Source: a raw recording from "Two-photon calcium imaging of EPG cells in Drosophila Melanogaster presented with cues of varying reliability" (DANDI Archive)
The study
Two-photon calcium imaging of EPG (head-direction) neurons in head-fixed Drosophila walking on an air-supported ball, asking how cue reliability shapes the head-direction signal and how cues are combined and learned.

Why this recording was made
One of many, here with a bright stripe and wind together, both in closed loop (moving with the fly's own turns). Adult female, fly 30, 60D05/GCaMP7f; brightness is a proxy for activity. The protocerebral bridge runs across the frame; each half maps all directions. Top: fluorescence, mean of 12 planes, so depth is lost. Bottom: rise above each pixel's 20th percentile in this clip; steady signal is removed, leftover brain movement can show. 183 frames, 0 to 59.47 s, about 0.33 s apart, each averaging 3 volumes. Rigid motion correction, smoothing, fixed contrast; rotated 90 degrees, possibly mirrored; scale not recorded. Excerpt chosen for most turning among three random stretches. Heading (cumulative degrees, every 1.5 s from 0 to 58.5 s): 0 7 17 77 88 66 57 61 76 -34 -29 -21 2 2 30 23 -1 57 77 74 -18 58 38 55 47 48 51 61 50 74 15 74 39 54 65 106 79 123 64 88. No cue onset is given.

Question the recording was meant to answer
Where along the bridge is EPG activity over time, and how, if at all, does it relate to the fly's turns with both cues present?

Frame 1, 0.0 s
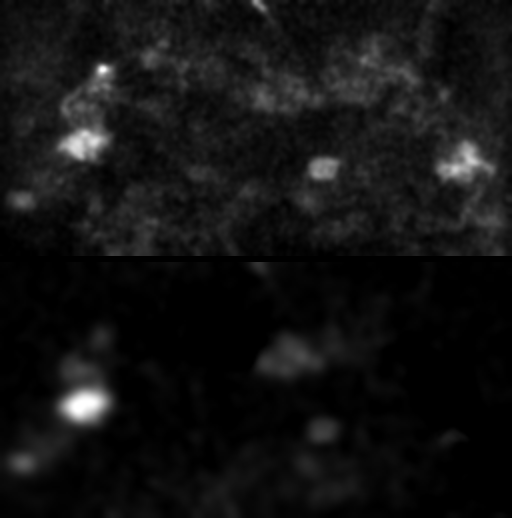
EPG neurons carry the fly's compass. Each takes input in one wedge of the ellipsoid body and sends an axon to one glomerulus of the protocerebral bridge, the arched neuropil crossing this field. In other work, recurrent excitation and broad inhibition keep one group of EPGs active as a "bump". Turning signals shift it, while visual and wind inputs, relayed by ring neurons, anchor it. Because each half of the bridge maps all directions, one bump should appear as two peaks, about half a bridge apart, moving together. Here stripe and wind both follow the fly's turns, so the test is whether the peaks track heading.

At the start (heading 0 by reference), EPG axons at one lateral end of the bridge are strongly active, with GCaMP7f well above its low level for this clip. A weaker, broader rise lies near the midline, at about the spacing expected for the partner peak. The opposite lateral end is bright in raw fluorescence but nearly absent from the rise, so it is near its own baseline for this clip; that could reflect dense labelling or steady calcium. The compact round spots below the arch are probably cell bodies or neurites outside the bridge, so I would not read them as heading. One frame cannot show tracking.

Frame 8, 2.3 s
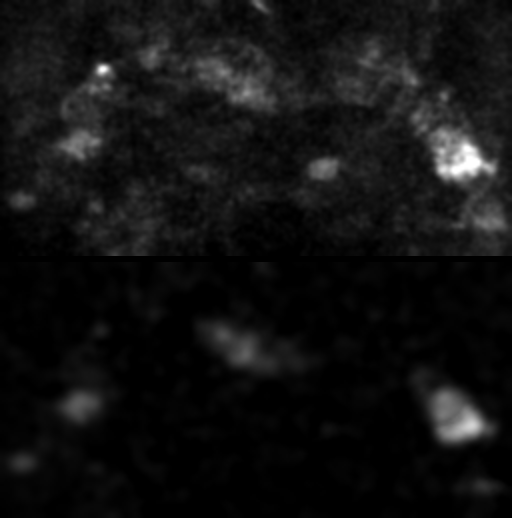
The EPG bump is shifting around the compass, and both copies move the same way along the bridge. Axons at the initially strong lateral end lose calcium fairly steadily, while those at the opposite end begin rising within 0.3 s. At about 1.0 s activity there spreads inward and the midline copy steps with it, but both fall back by 1.3 s; they advance again from about 2 s and hold. The midline peak moves into the half whose end is fading. This fits one bump wrapping around: as it leaves one lateral end, it reappears at the other. The overlap is probably neighbouring EPGs sharing the bump, prolonged by GCaMP7f's slow decay.

The newly active end is therefore not just dense labelling; its EPGs are modulated.

The match to turning is loose. Heading reads 7 degrees at 1.5 s and 17 at 3.0 s, yet the midline peak moves by perhaps one to one and a half glomeruli, nominally 45 degrees each. A brief turn between samples, or bump drift, could explain this.

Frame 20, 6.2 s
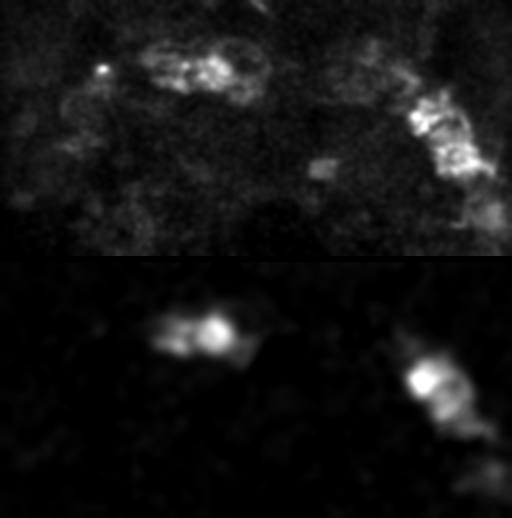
The EPG bump now moves with a real turn. Heading goes from 17 degrees at 3.0 s to 77 at 4.5 s, and both copies shift in the direction they had already begun to move. Between about 3.6 and 4.9 s, activity spreads inward from the newly active lateral end, while the other copy recruits EPGs farther from the midline. The initially active end has dropped to baseline, so the bump no longer straddles the wrap point.

After a near-pause to 5.6 s, both copies step again and brighten together by 6.2 s. This shared change supports one bump read out twice. Heading gains only 11 degrees from 4.5 to 6.0 s, so the late step could be an unsampled turn, lag or drift. The partner's brightening need not mean stronger drive: it is moving out of glomeruli near the midline that are also dim in this fly's wind-only recording, into brighter ones.

The total shift, roughly one to two glomeruli (45 to 90 degrees), fits the approximately 75-degree turn, but one turn cannot separate wind, stripe and self-motion input.

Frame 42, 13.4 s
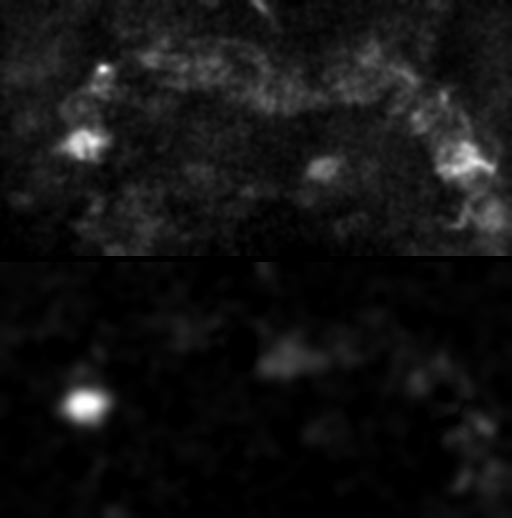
The EPG compass hovers, advances once more, then swings back. By 7.5 s both copies retreat along the bridge and dim as heading falls from 88 to 66 degrees. They step forward and brighten again at 8.5 s, then retreat and weaken by 9.8 s. The 8.5 s excursion falls between heading samples, so it could be a brief unsampled turn or an internal fluctuation. Both copies edge back at 11.8 s, then move forward by almost a glomerulus to a peak at 12.7 s, just after heading reaches 76 degrees at 12.0 s.

Heading then drops to −34 degrees by 13.5 s. At 13.1 s activity passes outward to the outermost EPGs of the active half as the originally active end begins to rise; by 13.4 s that end fires strongly, with a weaker partner near the midline. This ordered sweep covers about two glomeruli, roughly matching the 110-degree turn, and wraps again at the lateral end. Near-original positions at nearby headings suggest a stable offset, as anchoring would give, although self-motion integration could also do this. The copies' unequal brightness probably reflects labelling or baseline differences.

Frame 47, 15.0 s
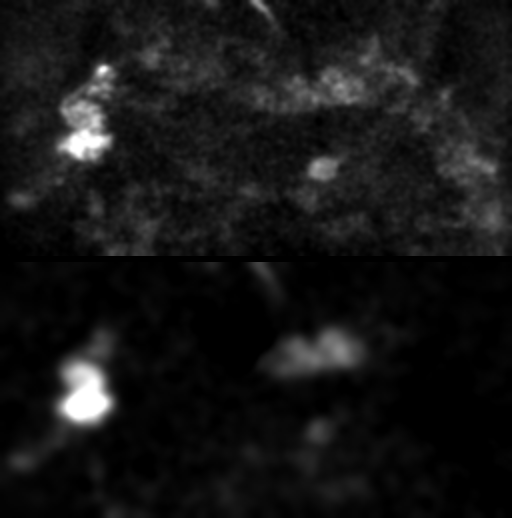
The EPG bump finishes its swing, then holds while the fly holds its heading. Between 13.4 and 14.1 s, EPGs at the strongly active lateral end brighten and recruit their next neighbour toward the midline, while the partner copy brightens and extends past the midline into the other half. Residual calcium at the opposite end decays, so the bump has cleared the wrap point. Both copies move opposite to the earlier positive turn, as expected for this negative one.

Heading is already −34 degrees at 13.5 s and −29 at 15.0 s, so the late recruitment is probably network lag and GCaMP7f rise time rather than a new turn. From 14.1 s both copies barely move. The bump now sits half to one glomerulus beyond its starting position at heading 0, roughly fitting −30 degrees and strengthening the case for a stable offset. Persistence could come from recurrent excitation, steady stripe and wind input, or both.

A spot beyond the active end brightens slowly, and a thin process appears to join it to that end, so it is perhaps the soma of some of these EPGs. The spot below the arch brightens together with surrounding tissue outside the bridge, so slight brain movement is the likelier cause there.

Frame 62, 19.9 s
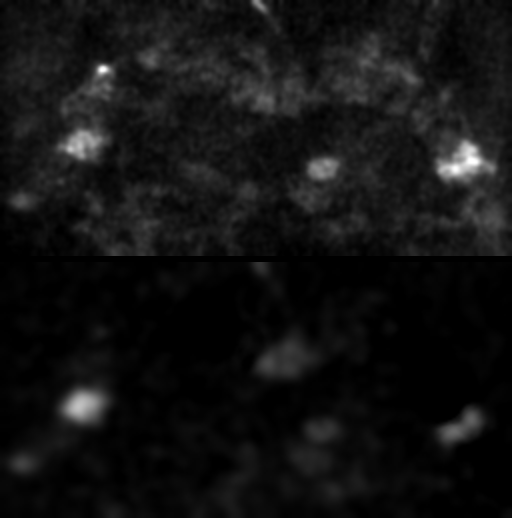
The EPG bump edges back toward the wrap point as the fly turns back toward heading 0. From 15.0 to 17.6 s, EPGs at the active lateral end stay strong while their inner neighbours fade, with a brief partial recovery at 16.7 s. The partner copy likewise withdraws from beyond the midline. The main step comes between 17.6 and 18.6 s: the strong end dims sharply and the opposite lateral end lights up, splitting that copy across the wrap. A small, brief return follows at 19.3 to 19.6 s before the split is restored.

Heading runs −29, −21, 2 and 2 degrees from 15.0 to 19.5 s, so slow drift, step and hold all fit, within GCaMP7f lag. The pattern resembles that soon after the start, also near heading 0, strengthening the case for a stable offset. Stripe, wind and self-motion remain inseparable here. The lower peaks probably reflect activity shared between neighbouring EPGs, or weaker drive.

The spot below the arch fades and returns together with the tissue around it, while the bridge shows no matching change. Slight brain movement therefore explains it better than heading activity.

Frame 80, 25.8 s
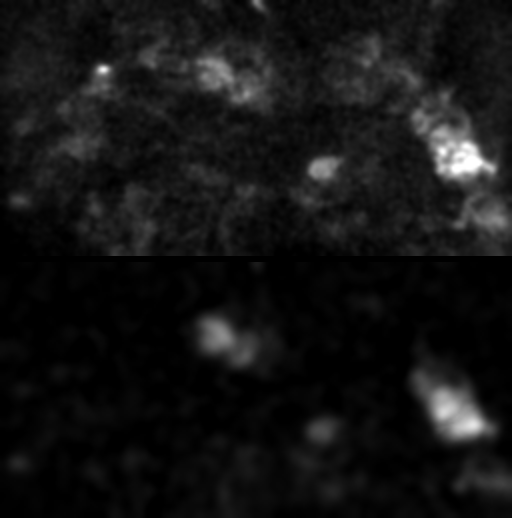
The EPG bump rocks back and forth across the wrap point, then moves clear of it as the fly turns. Activity swaps between the two lateral ends: the originally active end is strong at 19.9, 21.9 and 23.9 s, the opposite end at 20.9, 22.9 and 24.8 s. The midline copy shifts the matching way each time, as expected for one bump moving by roughly a glomerulus.

Heading agrees at 2 (19.5 s), 30 (21.0 s), 23 (22.5 s) and −1 degrees (24.0 s). The return at 21.9 s has no sampled counterpart, so it is probably a brief unsampled turn or drift.

As heading climbs to 57 degrees by 25.5 s, EPGs farther inward are recruited, the opposite end nears baseline, and the midline copy moves deeper into its half and brightens. This resembles the earlier positive-heading pattern, again favouring a stable offset.

One end nearly empties within a second, so slow GCaMP7f decay probably explains less of the early overlap than I suggested.

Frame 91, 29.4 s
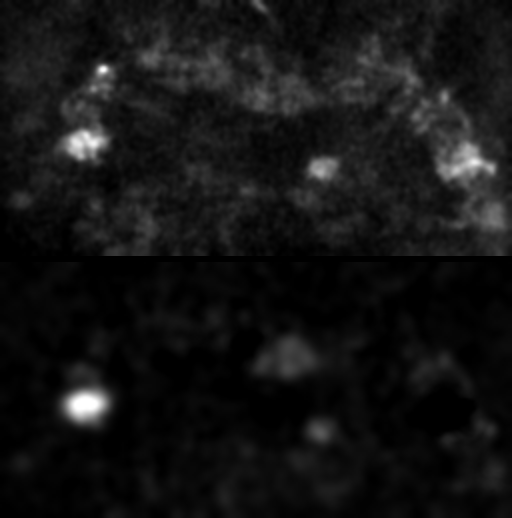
The EPG bump first advances with a positive turn, then swings rapidly back. As heading goes from 57 to 77 degrees by 27.0 s, EPGs farther inward join the active lateral group. By 28.1 s these inner EPGs dominate while the outermost ones fade, and the partner copy spreads away from the midline. A slight retreat at 27.1 s and another by 28.8 s are small enough to reflect brief turns or drift.

Between 28.8 and 29.4 s the bump sweeps back. At 29.1 s the inner EPGs have dimmed and the outermost ones dominate; by 29.4 s that group has fallen near baseline, the originally active end is strong, and a weak partner lies near the midline. This wrap of roughly two glomeruli fits the drop from 74 to −18 degrees between 28.5 and 30.0 s, and again favours a stable offset. Passing through the intermediate EPGs favours a fast sweep over a jump. Such quick silencing suggests that broad inhibition, probably with turn-driven excitation of the new site, moves the bump, though self-motion drive and cue correction cannot be told apart.

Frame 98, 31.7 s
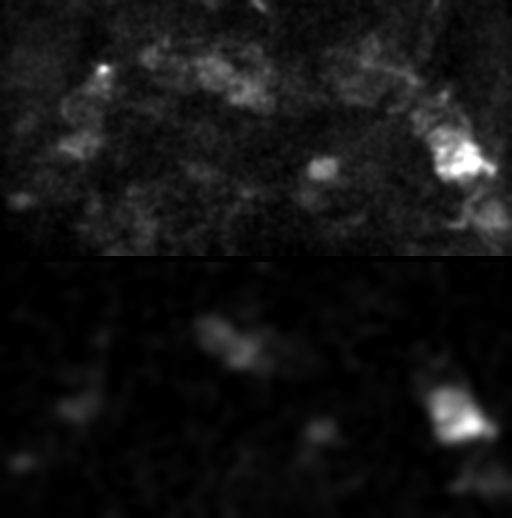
The EPG bump overshoots the wrap point, then travels back across it as the fly reverses its turn. From 29.4 to 30.1 s, EPGs at the originally active lateral end strengthen and recruit their inner neighbours, while the partner copy extends past the midline, completing the swing toward −18 degrees (30.0 s). By 30.7 s the inner neighbours have faded. At 31.0 s both lateral ends are active, and by 31.7 s the opposite end dominates, with the midline copy displaced into the fading end's half.

This return of about two glomeruli fits heading rising to 58 degrees by 31.5 s, again consistent with a stable offset. The midline copy's intermediate positions favour a sweep through neighbouring EPGs over a jump, although slow GCaMP7f decay could blend two sites.

The spot beyond the originally active end brightens while that end is active and is still elevated at 31.0 s, as the end quiets. It follows the end's activity smoothed over roughly two seconds, as it also does in this fly's wind-only recording. That is what a soma of those EPGs with slower calcium would show, though identity is not proven.

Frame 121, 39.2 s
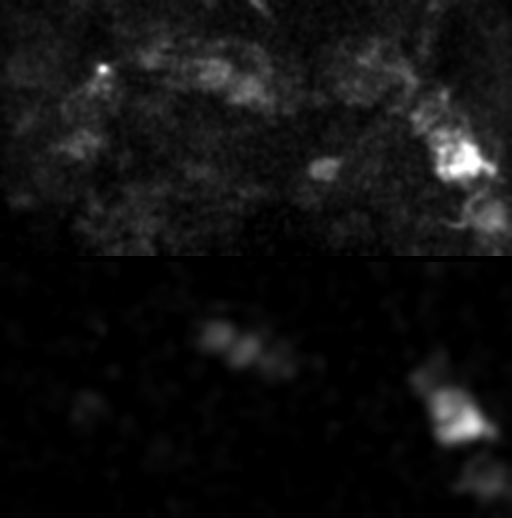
The EPG bump stays in the sector reached after the reversal but swings back and forth within it. At 33.0 s EPGs at the strongly active lateral end hold while residual calcium at the opposite end fades. By 34.3 s their inner neighbours join and the partner copy brightens farther from the midline, as heading rises from 38 to 55 degrees (33.0 to 34.5 s).

Between 34.6 and 35.6 s both copies retreat by more than a glomerulus and the originally active end lights up moderately. Both advance to a peak at 37.3 s, retreat again by 38.6 s and partly recover by 39.2 s. Sampled headings barely change (55, then 47, 48 and 51 degrees from 34.5 to 39.0 s), but both low points fall between samples. Allowing a lag of about 0.3 s, the bump lies in nearly the same place at 36.0, 37.5 and 39.0 s. The samples therefore do not contradict a stable offset; brief unsampled turns would explain the swings, although internal fluctuation remains possible.

Much of the partner's dimming comes from moving into near-midline glomeruli that are always faint. At 38.6 s total activity is about a fifth below that expected for the position, so weaker drive probably contributes there.

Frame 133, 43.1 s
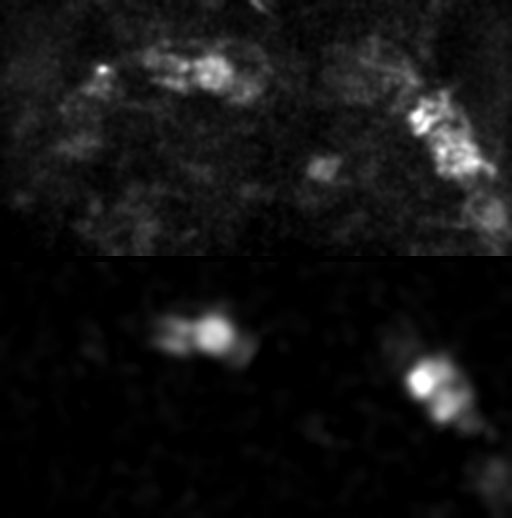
The EPG bump steps forward, slips back and advances again, this time in step with the sampled heading. From 39.2 to 41.2 s, the strongly active lateral group recruits its inner EPGs until they match or exceed the outermost ones, while the partner copy concentrates farther from the midline. Both retreat at 41.8 s and recover by 42.5 s. By 43.1 s the inner EPGs dominate, the outermost have nearly faded, and the partner copy is brighter and reaches still farther from the midline.

Heading runs 51, 61, 50 and 74 degrees from 39.0 to 43.5 s, so the directions agree. The first step and retreat seem large for 10-degree changes, probably because of missed peaks in the turn or uneven gain.

The final pattern resembles those at 6.2 and 28.1 s, also near 75 to 90 degrees, so the coarse offset persists despite the earlier wavering. Both copies look equally bright whenever they reach this position, so the brightening probably reflects brighter glomeruli more than stronger drive during the turn.

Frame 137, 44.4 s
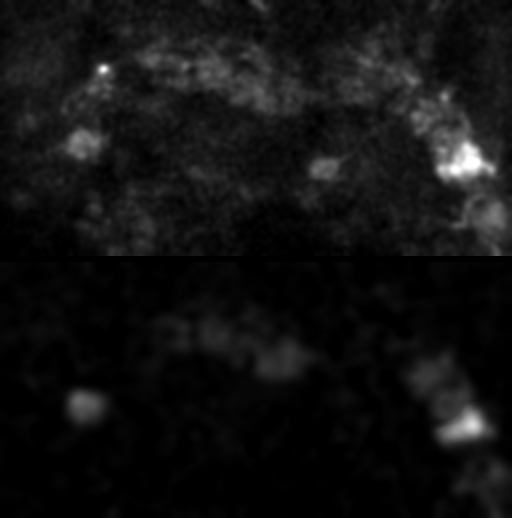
The EPG bump sweeps back toward the wrap point as the fly reverses its turn. Both copies hold and brighten slightly to 43.5 s. Then activity in the active lateral half passes outward from neighbour to neighbour: the inner EPGs fade, the outermost are recruited at 43.8 s and dominate by 44.1 s, and the originally active end lights up at 44.4 s. The partner copy moves toward the midline in the matching order.

Heading falls from 74 to 15 degrees between 43.5 and 45.0 s, so direction and rough size (one to two glomeruli) agree. Activity split across both lateral ends again accompanies a heading near 0 to 30 degrees, as a coarse stable offset predicts.

The ordered recruitment is clearer evidence of a sweep than at 31.7 s, probably driven by turning signals; stripe and wind could still contribute. The partner dims markedly because it moves into near-midline glomeruli, which are faint at every visit and also in this fly's wind-only recording; that points to weaker labelling there rather than a failing bump.

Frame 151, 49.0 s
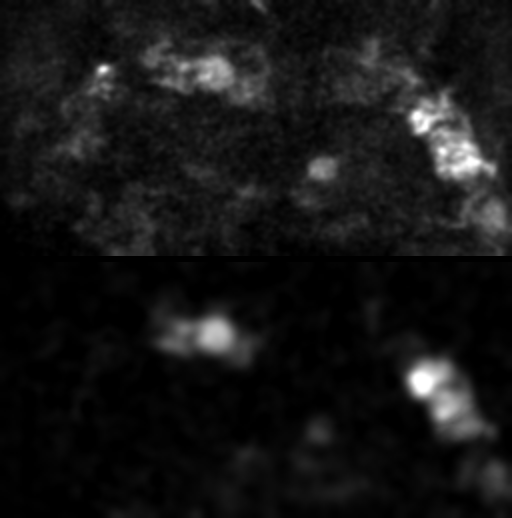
The EPG bump finishes its swing across the wrap point, returns as the fly turns back, then advances again. By 45.1 s EPGs at the originally active end rise somewhat more than the outermost ones at the opposite end, and the partner copy sits near the midline, as expected for 15 degrees. By 46.1 s the opposite end dominates again. At 46.7 s its inner EPGs have joined and the partner has moved away from the midline and brightened, fitting the rise to 74 degrees at 46.5 s.

Both copies retreat by more than half a glomerulus to a low point at 48.0 s, as heading falls to 39 degrees at 48.0 s, and are already recovering by 48.4 s. By 49.0 s the inner EPGs are strongest and the partner is brighter and farther out, farther forward than at 46.7 s, near 74 degrees. This peak lies between the heading samples of 39 degrees (48.0 s) and 54 (49.5 s), so a brief missed turn could explain it; drift remains possible. The direction of tracking is clearer than its size, even with both cues present.

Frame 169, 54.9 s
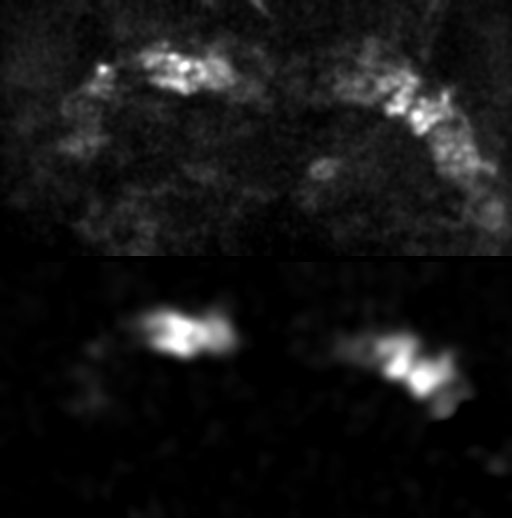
The EPG bump slips back, then follows the fly's turns to its most advanced position so far. By 50.0 s both copies retreat and dim, leaving the outermost EPGs of the active lateral group strongest. Heading reads 54 degrees at 49.5 s, so the forward position at 49.0 s was transient, probably an unsampled turn or brief drift.

From 51.0 to 52.9 s, activity passes inward from neighbour to neighbour as heading climbs from 65 to 106 degrees (52.5 s), and the partner copy extends farther from the midline. Both retreat and dim by 53.9 s (79 degrees at 54.0 s), then advance again. By 54.9 s EPGs nearer the midline, little active in earlier positive turns, fire strongly, as expected approaching 123 degrees (55.5 s), the clip's largest sampled heading.

New headings thus recruit new EPGs in order, extending the coarse offset. Brightening with each advance could reflect turn-linked drive or uneven labelling; stripe, wind and self-motion remain inseparable.

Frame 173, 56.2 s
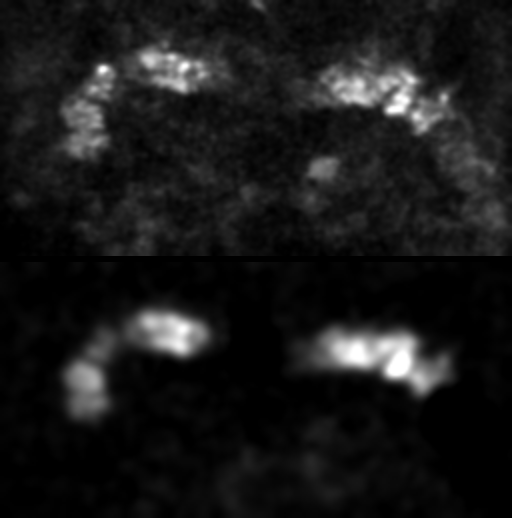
The EPG bump keeps advancing, reaching its most forward position yet. In the leading group, the outermost EPGs fall to baseline by 55.5 s while activity spreads toward the midline, with the clearest step between 55.9 and 56.2 s. In the other half, EPGs nearest the midline fade and activity passes outward: the EPGs of the originally active lateral end come on from 55.2 s and are strongest at 56.2 s. The bump now approaches that end from the side opposite to its earlier visits, so it has covered most of the compass circle.

This paired shift of one and a half to two glomeruli agrees in direction with the turn to 123 degrees (55.5 s), but the last step comes 0.7 s after that sample. Network and GCaMP7f lag could explain part of it; a further unsampled turn or bump drift could explain the rest. Bump positions so far span roughly 250 to 280 degrees, while sampled headings span 157, so the bump has outrun the sampled turn.

Each copy now spans more glomeruli and total activity is raised, probably because new sites rise before old ones decay during a fast sweep, although weaker inhibition could also broaden it.

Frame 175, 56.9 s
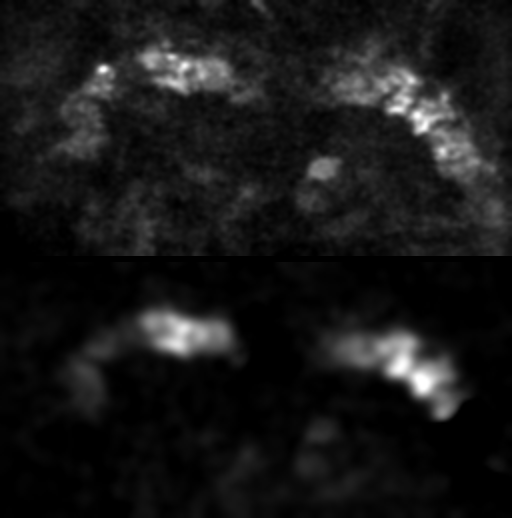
The EPG bump turns back from its most forward position, and both copies again move the same way along the bridge. The larger step comes after 56.5 s. In the leading group, EPGs nearest the midline lose calcium while their lateral neighbours take over as the brightest. In the other half, EPGs of the lateral end drop toward baseline and activity extends toward the midline. The paired shift is about one glomerulus and fits the fall from 123 toward 64 degrees (55.5 to 57.0 s).

The partner copy is narrowing as its old site fades, which favours residual calcium and GCaMP7f decay over lasting loss of inhibition as the reason for the earlier broadening. The leading copy stays broad.

EPGs farther toward the leading group's lateral end also brighten in raw fluorescence but show little rise. They have probably been active through much of this clip, so baseline subtraction hides part of their return. Stripe, wind and self-motion could each drive this shift.

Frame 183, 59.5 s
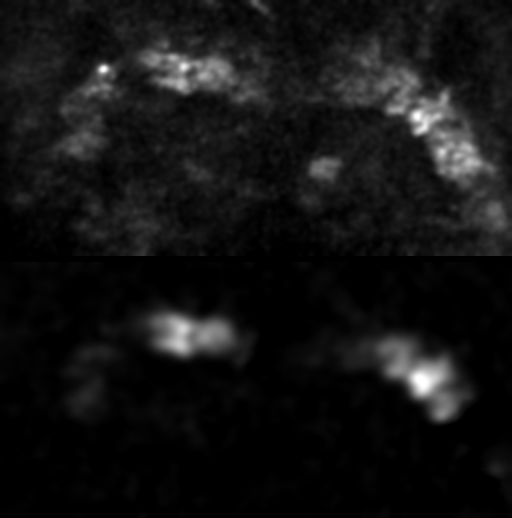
The EPG bump finishes slipping back, then steps forward by about a glomerulus and settles. From 56.9 to 58.2 s, EPGs nearest the midline in the leading group lose calcium while activity spreads to its lateral neighbours. The partner copy dims and its farthest-out activity fades. By 58.5 s the leading group's outermost EPGs quiet, its middle ones brighten and the partner recovers. Little moves after 59.1 s.

Heading falls to 64 degrees at 57.0 s and rises to 88 at 58.5 s, so the directions agree. The retreat beyond 57.0 s could be network or GCaMP7f lag, or an unsampled lower heading. The leading copy's inner tail decays over about a second, again favouring residual calcium over lasting loss of inhibition. Baseline subtraction exaggerates the leading copy's dimming, because its lateral EPGs stay bright in raw fluorescence.

The bump settles farther forward than at 6.2 s, although heading then was also near 88 degrees: EPGs nearer the midline stay active and the outermost are quiet. The offset has probably shifted by up to about a glomerulus since the large excursion, unless heading moved after the last sample.

Across the clip, the bump follows turn direction with a coarse offset and a lag near 0.3 s; stripe, wind and self-motion cannot be separated.

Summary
EPG neurons hold the fly's compass as one patch of activity, the bump, read out as two copies about half a bridge apart. In other work, recurrent excitation and broad inhibition maintain it, turning signals move it, and ring neurons carrying visual and wind cues anchor it. Here GCaMP7f rose first at one lateral end, with a weaker partner near the midline (0.0 s). The bump wrapped to the opposite end and advanced with positive turns (to 6.2 s), peaked again at 12.7 s, then swung back by 13.4 s and held to 15.0 s near −30 degrees. It rocked across the wrap point (about 20 to 25 s), advanced, swept back by 29.4 s and returned by 31.7 s. It then swung back and forth while sampled headings stayed nearly steady (34 to 39 s). Later turns moved it forward and back (43 to 49 s), and it advanced to its extreme at 56.2 s, having covered most of the circle. It then slipped back and settled short of that extreme by 59.5 s.

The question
Largely answered for direction. EPG activity occupies two paired sites that move the same way along the bridge. Allowing a lag of about 0.3 s, bump position follows heading closely (correlation 0.96 over 40 samples), and it moves in the direction of all 21 sampled turns larger than 15 degrees. Similar headings usually return the bump to similar places: near −20 to −30 degrees at 15.0 and 30.1 s, and near 75 to 90 degrees at 6.2, 28.1 and 43.1 s. The shifts at 28.8 to 29.4 s and 43.5 to 44.4 s show activity passing between neighbours during a turn. The bump moves somewhat more than the fly turns, roughly 1.2 to 1.3 degrees per degree, though uneven glomeruli make this coarse. Excursions at 8.5, 35.6, 38.6 and 49.0 s fall between heading samples, so they do not by themselves show drift. From about 55 s the bump sits farther forward than earlier headings predict. With both cues in closed loop, stripe, wind and self-motion cannot be separated.

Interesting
First, the bump reaches farther at 56.2 s than the turn to 123 degrees predicts, and at 88 degrees it ends up to about a glomerulus ahead of its place at 6.2 s. This could be an offset shift after a fast sweep, or missed turns. The displacement is clear, its cause uncertain. Full-rate heading would test it, as would a longer stretch after the excursion.

Second, the copies are unequal: lateral-end EPGs far outshine their midline partners at 15.0 s, yet the copies are closer in brightness at 59.5 s. Glomeruli beside the midline are faint in this fly's wind-only recording too, and position along the bridge accounts for most changes in total activity here. Uneven labelling or cell number is therefore likelier than changing drive; activity about a fifth below expectation at 38.6 s is an exception. A calcium-insensitive marker would test this.

Third, the compact spot beyond the originally active end follows that end's activity smoothed over about two seconds (correlation 0.97), and does so in the wind-only recording as well. It is probably a soma or neurite of those EPGs with slower calcium; confidence is moderate. Tracing it through the unaveraged planes would help. The spot below the arch instead changes with surrounding tissue, so it probably reports slight brain movement.

